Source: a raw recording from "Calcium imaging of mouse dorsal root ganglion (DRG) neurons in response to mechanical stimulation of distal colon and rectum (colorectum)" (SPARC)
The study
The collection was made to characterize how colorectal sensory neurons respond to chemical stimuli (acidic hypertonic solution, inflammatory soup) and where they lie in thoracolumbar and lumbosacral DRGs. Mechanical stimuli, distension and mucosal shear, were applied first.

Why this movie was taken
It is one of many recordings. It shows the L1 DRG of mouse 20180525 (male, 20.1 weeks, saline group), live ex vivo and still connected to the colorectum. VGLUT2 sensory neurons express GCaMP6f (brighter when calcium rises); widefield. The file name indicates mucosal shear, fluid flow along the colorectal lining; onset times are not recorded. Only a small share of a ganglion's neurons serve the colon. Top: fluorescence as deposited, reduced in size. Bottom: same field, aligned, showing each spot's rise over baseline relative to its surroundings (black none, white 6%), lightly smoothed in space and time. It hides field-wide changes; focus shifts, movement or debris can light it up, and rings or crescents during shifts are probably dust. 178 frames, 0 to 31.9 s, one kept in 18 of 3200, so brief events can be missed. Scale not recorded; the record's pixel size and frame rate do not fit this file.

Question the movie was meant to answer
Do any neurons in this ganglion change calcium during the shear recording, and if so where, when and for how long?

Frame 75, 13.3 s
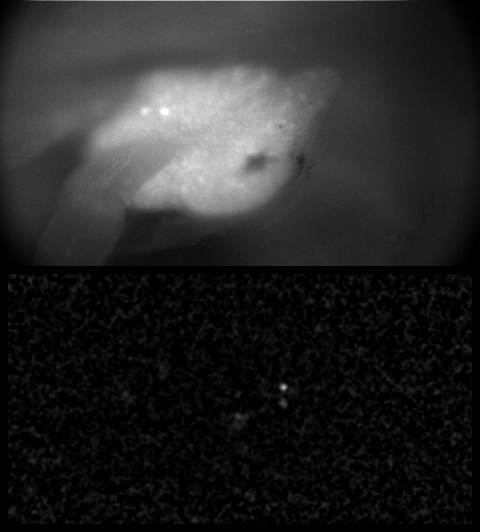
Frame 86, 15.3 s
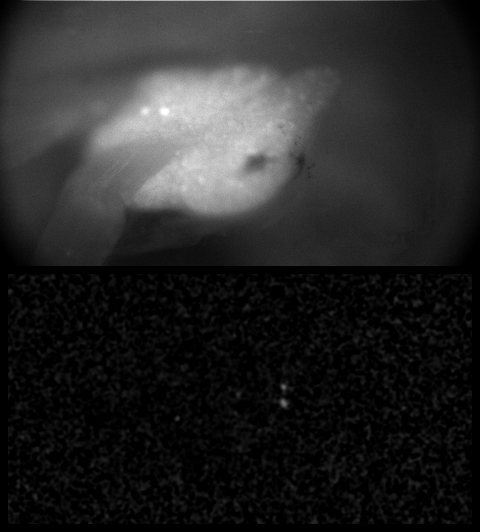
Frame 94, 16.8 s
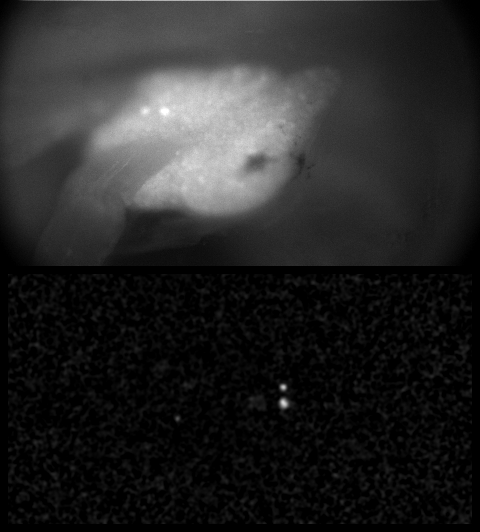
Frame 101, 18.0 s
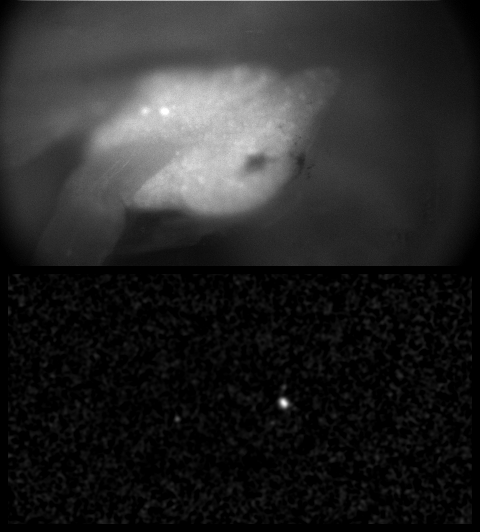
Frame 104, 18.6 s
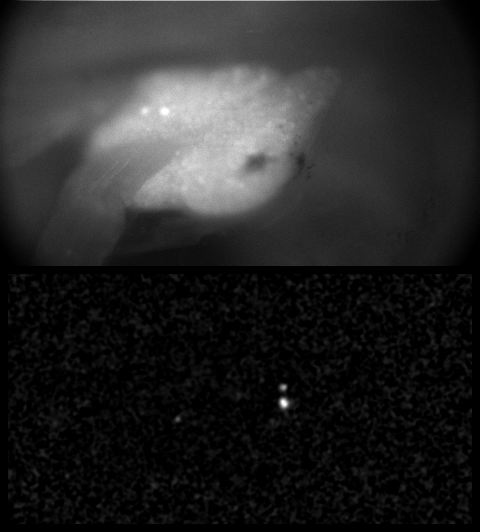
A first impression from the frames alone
One neuron gains calcium smoothly for about 19 s without steps, beside a cell that shows sharp steps. Frames: the companion rises gradually from about 12.6 s, is at the top of the map scale from about 18 s, and the notes put its fluorescence near 10% at about 21 s, ebbing to about 8% by the end. No jump or full decay is seen, while its neighbour in the same optical conditions steps and clears in about a second. Established: GCaMP6f fades within about a second after a single burst, so calcium must keep entering or clear very slowly. Inference: (a) tonic firing too fast to resolve, as a slowly adapting afferent might do under sustained flow; (b) subthreshold depolarization or store release without spikes; (c) impaired clearance; (d) a satellite-glia signal, less likely if the reporter is confined to neurons. It is the best shear candidate here because the notes report it flat in a probable distension recording, but flow timing is unknown.

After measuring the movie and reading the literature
Slow, stepless calcium plateau in one sensory neuron
One nerve cell in a mouse sensory ganglion brightened over about six seconds and stayed bright while the cell next to it flickered, and a few other cells in the same ganglion did much the same, two of them in distension recordings, so the behaviour is real but cannot be credited to fluid flow.

The tests that would decide the cause cannot be run here: there are no valve times, spike records, drugs or full-rate frames, and the one available repeat at the same focal plane is a distension run. What follows is about what is seen.

A small spot near the far margin of the ganglion brightens slowly and stays bright. Measured on the raw panel against its own surround, it is flat to 12.4 s, half-way up at 16.2 s, peaks at 10.8% near 21 s and is at 8.7% at the end. Elsewhere on the ganglion the same measure never exceeds 1.8%, drift is at most 0.12 px and raw pixels are unsaturated. The first reader's description holds, with two corrections: the rise has an early shelf, and the neighbour's bursts take up to three seconds to clear.

The contrast with the neighbour is real. The same detector that finds the neighbour's steps at 15 SD finds at most 4 SD here. It would have caught 4% transients on the plateau nine times in ten, but only 39% of 3% ones and none of 2%, so small per-spike steps are not excluded. With the neighbour's kinetics the plateau needs very regular firing near 8 Hz or more, or regular firing that happens to alias with the 5.55 Hz sampling; irregular firing would ripple visibly. The source paper quotes about 5 Hz as the maximum for mouse colorectal afferents. I lean towards slow calcium handling or small steady entry, but this is inference.

Is it a shear response? The site is flat in the same-plane distension recording, where the neighbour is active, which favours it weakly. Against it, the kind of event is not confined to shear files. By one post hoc rule, 5 of 22 active site-recordings at 4 sites are smooth and long, in 2 of 3 distension and 2 of 3 shear files counting this one. Two files have none. One of these sites, (184,241), rises during the distension file and is still 7.6% up when the shear file opens, falling late. Another, (133,261), is dim in lyr2_1 and bright throughout lyr2_2, but its onset was not seen. File order is inferred from names. All of this is one ganglion in one mouse.

The record and source text do not describe it. Summation and post-train plateaus in DRG somata are known, so this is a new case of a known kind. The paper's 3%-in-200-ms rule would probably miss such cells, although I did not run that pipeline.

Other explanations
1) Ordinary fast tonic firing with normal 1.3 s kinetics (about 28%). For: at 8 Hz spikes merge and raised fluorescence tracks rate (PMC6513768); per-spike size varies between cells; at 5.55 Hz sampling, very regular firing near 5.6 or 11 Hz could alias to a smooth trace. Against: a 10.5% plateau otherwise needs regular firing at about 8 Hz or more with steps of about 1% (simulated RMS 0.34-0.39, observed 0.31); regular 4-5 Hz gives 0.48-0.63, Poisson at least 0.87 at any tested rate. The papers report steps of 3% or more and colorectal maxima of about 5 Hz.
2) Shear-evoked slowly adapting response (about 10%, overlapping the others). For: flat in the one same-plane distension run. Against: no flow onset; similar events in 2 of 3 distension files; no repeat.
3) Unhealthy soma, store release, or non-neuronal source (about 12%). Not excluded; reporter is VGLUT2-Cre driven.
4) Focus, drift, debris or display artefact (about 3%). Against: null map, sub-pixel drift, unsaturated raw data.
5) Leakage from the neighbour (under 2%). Against: 15 px away, different time course.

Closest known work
Nearest: PMC6513768 (opened in passages). Same group and preparation, 100 frames/s, which fits 3200 frames in 32 s. Same: summation above 0.5 Hz gives a gradual baseline rise; above 4 Hz raised fluorescence stands for firing rate. Differs: electrically driven, L6, typical return in 1-2 s. What is left as new: a stepless rise held for at least 12 s to the end of the file, without electrical drive, in an L1 soma.
PMC6709205 (opened in passages): GCaMP6s in parvalbumin DRG neurons; over 50 spikes gives a plateau in decay or slope change in rise; blocking SERCA or PMCA prolongs transients. Differs: other indicator, known trains, not visceral.
PMC5106201 (opened in passages): gradual rise with repeated stimuli from slow GCaMP3 off-kinetics.
PMC11017743 (opened in passages): spontaneous GCaMP6s transients, mostly lidocaine-blocked.
PMC3791392 (opened in passages): maintained firing of colorectal endings under stretch as discrete transients blocked by tetrodotoxin; endings, not somata.
PMC7991386 (opened): source paper, as described.

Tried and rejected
Focus, drift, debris: drift at most 0.12 px, null maximum 1.8% against 10%. Clipping and processing: the map panel is smoothed in space and time and saturates, so it could by itself smooth and flatten a trace; all numbers therefore come from the raw panel. That panel is reduced in size, which mixes nearby cells, and is thinned 1 in 18, which can hide brief events or alias regular ones but cannot create a 10% local rise. Neighbour bleed-through: r 0.15. Two cells in the two-lobed spot: sub-ROIs follow the same course within noise. Up to 12 equal non-decaying steps (1% or more each) rejected; 20 marginal (4% of simulations), 40 or more allowed. My earlier wording that all 3 distension recordings and 4 of 5 movies show the event: withdrawn after the census; 2 of 3 and 3 of 5. Not testable here: shear causation (valve times), spikes or tetrodotoxin, glia, full-rate ripple. No other mouse was opened (limit of five).

